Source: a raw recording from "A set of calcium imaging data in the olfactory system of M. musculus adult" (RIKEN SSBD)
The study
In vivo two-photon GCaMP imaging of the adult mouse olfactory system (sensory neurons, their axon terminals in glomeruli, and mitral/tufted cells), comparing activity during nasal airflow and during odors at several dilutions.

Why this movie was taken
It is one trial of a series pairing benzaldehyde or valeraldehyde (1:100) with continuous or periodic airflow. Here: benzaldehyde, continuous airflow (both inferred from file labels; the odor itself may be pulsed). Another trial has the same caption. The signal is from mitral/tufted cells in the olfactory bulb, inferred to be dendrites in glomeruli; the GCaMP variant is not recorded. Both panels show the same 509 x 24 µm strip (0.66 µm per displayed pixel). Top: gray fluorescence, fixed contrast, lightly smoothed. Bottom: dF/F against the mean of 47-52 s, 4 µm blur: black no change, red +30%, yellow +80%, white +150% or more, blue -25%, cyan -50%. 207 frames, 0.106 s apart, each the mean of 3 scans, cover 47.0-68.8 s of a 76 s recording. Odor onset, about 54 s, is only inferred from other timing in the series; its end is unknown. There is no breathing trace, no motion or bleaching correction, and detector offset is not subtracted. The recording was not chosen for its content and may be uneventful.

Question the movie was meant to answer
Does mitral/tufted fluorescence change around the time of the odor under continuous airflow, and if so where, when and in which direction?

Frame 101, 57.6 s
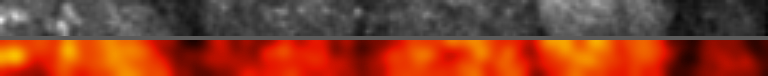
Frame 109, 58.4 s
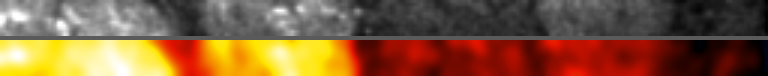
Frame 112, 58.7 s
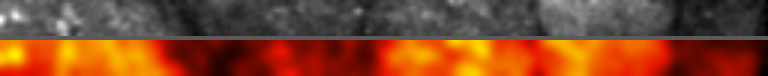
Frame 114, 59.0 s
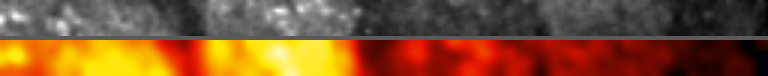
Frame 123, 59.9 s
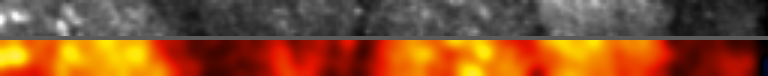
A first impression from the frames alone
Fixed firing order among glomeruli that does not follow distance. In cycle after cycle the first patch peaks, the end patch follows about 0.13 s later, the sharply bordered patch comes next, and the mid-strip neighbour is usually last, about 0.3 s after the first. The latest territory touches the earliest one, so a wave spreading through the tissue does not explain the order. At 58.4 and 59.0 s the first and end patches are high while the other two are low; at 58.7 and 59.4 s this reverses. Phase coding within a sniff is known for mitral/tufted cells. Here it persists under nominally continuous flow and stays stable while amplitudes change several-fold, suggesting that phase and amplitude are set separately.

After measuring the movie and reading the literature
Glomeruli fire in an odor-specific repeating order
In one mouse's olfactory bulb under steady airflow, four neighbouring patches lit up in the same order on every measured 0.6-second cycle of one odor, and two of them swapped order with a second odor, which fits known timing codes for smell.

First, what could not be tested: there is no valve or breathing record, no blank trial, no sensory-axon imaging and no other concentration here. The cause of the lags, and the claim that phase and amplitude are set separately, remain open.

What is seen is solid. During benzaldehyde in continuous airflow four patches, presumably glomeruli, oscillate at 1.66 Hz only during the odor epoch. After the earliest patch (B), the end patch (A) lags 137 ms, the sharply bordered patch (D) 255 ms and the mid-strip neighbour (C) 324 ms. The order holds in 8 of 8 cycles here and 8 of 8 in the replicate, in sub-regions and without gamma removal. Phase jumps at patch borders, and the latest patch touches the earliest, so a spreading wave is out.

Several measurements narrow it. On the first pulse C precedes or ties D. Amplitudes vary only 1.25- to 1.6-fold over the fitted cycles. C is about half a cycle from B, so late and opposed look alike. Lags differ by 8-27 ms between the two trials. Under periodic flow the full order holds in only 6 of 8 cycles, because D and C tie. Under valeraldehyde it holds in 0 of 24, and A's left and right parts differ by 48-73 ms, so A may be more than one glomerulus.

That failure is the informative part. D follows A in 24 of 24 benzaldehyde cycles and leads it in 24 of 24 valeraldehyde cycles, also by cross-correlation and on the first pulse in 6 of 6 movies. The order therefore depends on odor as well as place. Neither indicator kinetics, scan timing nor three-scan averaging can produce that swap. The larger of the two usually leads, but not in movie 135. All six movies show one strip, presumably in one animal.

The reader was struck that order persists under 'nominally continuous flow'. The more ordinary reading is pulsed odor: periodic-flow trials show 1.66 Hz in plain air, continuous-flow trials only during odor. This is inferred.

The biology is known. The nearest paper opened, PMC6597857, reports glomerulus- and odor-specific latencies in sensory input and mitral/tufted cells; PMC6397951 reports glomerulus-set latencies, and PMC9145232 mitral/tufted following of odor pulses. The probable source, Iwata et al. 2017 (not openable), announces phase coding of odor identity in its title. Little is left as new.

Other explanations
1. Travelling wave through tissue. Against: phase jumps at borders, and latest abuts earliest. Under 3%.

2. Indicator or rise-time differences between patches. Against: order survives steepest-rise timing, and A/D reverse with odor (24/24 against 24/24). Under 5% as main cause; may shift single lags by tens of ms.

3. Sensory-input timing (odor sorption in the nose, receptor kinetics) versus bulb inhibition. Not separable. For inhibition: C and B near antiphase, B undershoots after odor, and in 129 D and E dip 4-5 SD as B rises. Against: that dip is absent in the main movie (D -0.9, E -0.5 SD; C -2.3). Both may contribute.

4. Stronger patches simply respond earlier. For: in 5 of 6 movies the larger of A and D leads. Against: in 135 A is larger (0.67 against 0.25) yet D leads in 8/8 cycles; B leads here although A is larger. About 15% as main cause.

5. Leftover flow modulation or breathing as the clock. Against: no 1.66 Hz rhythm without odor in 3 of 3 continuous trials. Valve-linked pressure pulses during odor are not excluded without a blank.

6. Averaging, projection or excerpting. Each frame averages 3 scans (0.106 s), the same for all patches, so it blurs lags but cannot reorder them by odor; region averaging survives sub-regions. A faster rhythm aliased to 1.66 Hz is not strictly excluded, but the stated 0.6 s sniff period matches. The excerpt holds the whole odor response.

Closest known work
Nearest paper opened: PMC6597857, Short & Wachowiak 2019 (passages). Same: two-photon imaging of mitral/tufted cells under artificial inhalation; glomerulus- and odor-specific latencies that begin in sensory input and broaden in output neurons. Differs: single inhalations, not repeated odor cycles in steady flow. What is left beyond it: the repeating order under continuous flow in one strip, which the probable source was apparently designed to measure.

PMC6397951 (2019; passages). Same: onset latency set by the glomerulus, spread about 150 ms. Differs: juxtaglomerular cells.

PMC9145232 (passages). Same: mitral/tufted cells follow odor pulses at 2 Hz and above with air flow held steady. Differs: electrophysiology; no order among glomeruli in the passages read.

PMC7378796 (passages). Same: sniff-locking of input and output neurons. Differs: respiration is the clock.

Iwata et al. 2017 (no PMC id found; not opened; known through citations). Probably the source of these data.

PMC8059884 (abstract opening only): variable onset latency of glutamate input to mitral/tufted dendrites. PMC12236928 (abstract opening only): earliest glomeruli in a sniff carry odor identity across concentrations.

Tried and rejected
Duplicate frames, saturation: none that matter.
Noise: 300 of 300 re-fits kept the order.
Display gamma, patch sub-regions, sine-fit bias: order unchanged in 128 and 129.
Motion: at most 0.1 px in 5 of 6 movies; in 135 the shift estimate failed (207 px, not physical, because the response pattern changes), so motion there is unmeasured.
Bleed from B into C: subtracting 10-20% moves C only to 317-320 ms.
Uniform phase inside A: holds for benzaldehyde (left-right 147/131 and 161/161 ms under continuous flow), but under valeraldehyde A's left and right parts differ by 48-73 ms, so A may contain more than one glomerulus.
Early dip at first pulse: present in 129, absent in 128, rejected as unreliable.
Plain mean/SD of lags near half a period gave wrap-around values (SD 170-280 ms); replaced by circular statistics.
Lag against amplitude: mixed correlations; independence not shown.
Lags relative to B are unreliable in 135, where B hardly oscillates; D minus A was used.
Other concentrations and sensory-axon movies were not offered.

